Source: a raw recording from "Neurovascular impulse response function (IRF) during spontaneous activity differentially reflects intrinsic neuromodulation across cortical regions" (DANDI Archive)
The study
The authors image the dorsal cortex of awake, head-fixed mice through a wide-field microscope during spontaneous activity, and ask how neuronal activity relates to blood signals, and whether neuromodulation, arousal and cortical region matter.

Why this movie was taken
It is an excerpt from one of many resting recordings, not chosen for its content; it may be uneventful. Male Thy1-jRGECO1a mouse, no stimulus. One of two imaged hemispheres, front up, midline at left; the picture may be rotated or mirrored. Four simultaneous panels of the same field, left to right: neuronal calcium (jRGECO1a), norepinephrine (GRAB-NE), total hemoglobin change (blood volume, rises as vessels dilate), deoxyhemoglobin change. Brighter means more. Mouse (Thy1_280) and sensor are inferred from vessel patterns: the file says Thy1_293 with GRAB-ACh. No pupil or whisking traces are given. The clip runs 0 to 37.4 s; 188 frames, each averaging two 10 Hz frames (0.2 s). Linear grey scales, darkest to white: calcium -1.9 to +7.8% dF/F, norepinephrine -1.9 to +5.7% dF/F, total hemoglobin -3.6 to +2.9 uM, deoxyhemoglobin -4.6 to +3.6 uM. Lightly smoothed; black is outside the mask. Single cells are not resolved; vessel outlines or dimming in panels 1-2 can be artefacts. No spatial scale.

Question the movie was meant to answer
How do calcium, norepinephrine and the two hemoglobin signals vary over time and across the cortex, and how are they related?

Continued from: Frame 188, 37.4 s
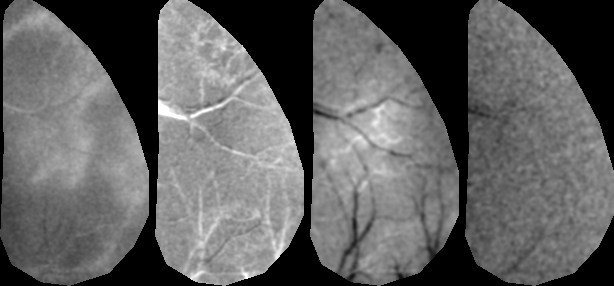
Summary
Excitatory neurons, norepinephrine axons and vessels interact here: firing can dilate nearby arterioles, while arousal-linked norepinephrine may constrict vessels more broadly. The clip opens in hyperemia, and total hemoglobin falls to -1.4 uM by 2.6 s as GRAB-NE and deoxyhemoglobin rise. The cortex then swings about every two seconds between low volume (10.0, 16.6, 18.6, 31.2 s) and refilling (11.0, 17.4, 19.4, 30.0 s), largely hemisphere-wide, with veins and presumed arteries swinging together with the tissue.

Neurons alternate between a lateral territory and a medial, central and posterolateral one. Brief pulses of the second (for example 4.8, 10.0, 16.6, 18.6, 31.2 s) occur near the volume troughs, and volume peaks about 0.8 to 1 s later. Three strong bursts peak near 13.0, 27.2 and 36.8 s, probably with arousal or movement. Each leaves a central-lateral volume patch within roughly a second (13.4 to 14.0, 27.8 to 28.4, 37.2 to 37.4 s). Volume falls over most remaining tissue after the first two and is low there during the third.

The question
Calcium is the most regional signal; one shared time course explains about 75% of its variance, against 87 to 97% for the other three. Local total hemoglobin follows local calcium by about 1 s in central, frontal, medial and lateral tissue (r 0.5 to 0.7), which supports neurovascular coupling on top of the global swings. Those swings also follow the broad calcium pulses: volume gains 0.7 uM on average in the 0.8 s after a pulse, far beyond chance alignment. A shared systemic rhythm could still drive both.

Deoxyhemoglobin follows volume consistently, as an inverse about 0.4 s later (r -0.8 for the faster swings), as washout predicts; veins swing up to twice as far as tissue with no resolvable drainage delay. More slowly, it is lowest when calcium is high (r -0.9; about -1.6 uM in the most active fifth of frames, +0.4 uM in the quieter half). This reaches quiet tissue too, so arterial oxygen may contribute: breathing can raise cortical oxygenation without local hyperemia [PMC6893036].

GRAB-NE opposes volume (r -0.6), and rises after the first two bursts as volume falls. This fits constriction, but it changes by about -0.8% per uM on fast and slow time scales and shows no reliable lead, so blood absorption could produce much of it. At 34.2 s both dip together, and at 9.4 s volume falls without a GRAB-NE rise, so neither account is complete. One short clip without behavior cannot establish cause or effects of arousal.

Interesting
First, the broad pulses recur with similar maps (r 0.75 to 0.9), while lateral firing has the opposite pattern, and each pulse tends to precede refilling. The same order appears in four other recordings, from this mouse and two others. I am confident of the timing, but not of cause: pulses coincide with volume troughs, so part of the calcium rise could be uncorrected absorption, although it is strongest posteriorly and absent laterally while the trough is nearly uniform. Recording breathing, whisking and pupil, and triggering pulses optogenetically, would separate these.

Second, posterolateral neurons join every burst yet gain no lasting matching volume patch (local r about 0.1 at 1 s). Coupling may be weaker there, or constriction stronger. I am moderately confident in the pattern but not its cause, since edge optics and movement could contribute. Region-by-region response functions over many bursts, with norepinephrine receptors blocked, would test this.

Third, fine central-lateral branches and the distal ends of presumed posterior arteries brighten at 37.4 s while their trunks stay low. Dilation may begin in active tissue and spread upstream, as reported in awake mice [PMC7481125]. Confidence is low to moderate, because vessel identity is inferred and the clip ends there. Two-photon measurements of diameter along identified arterioles would test it.

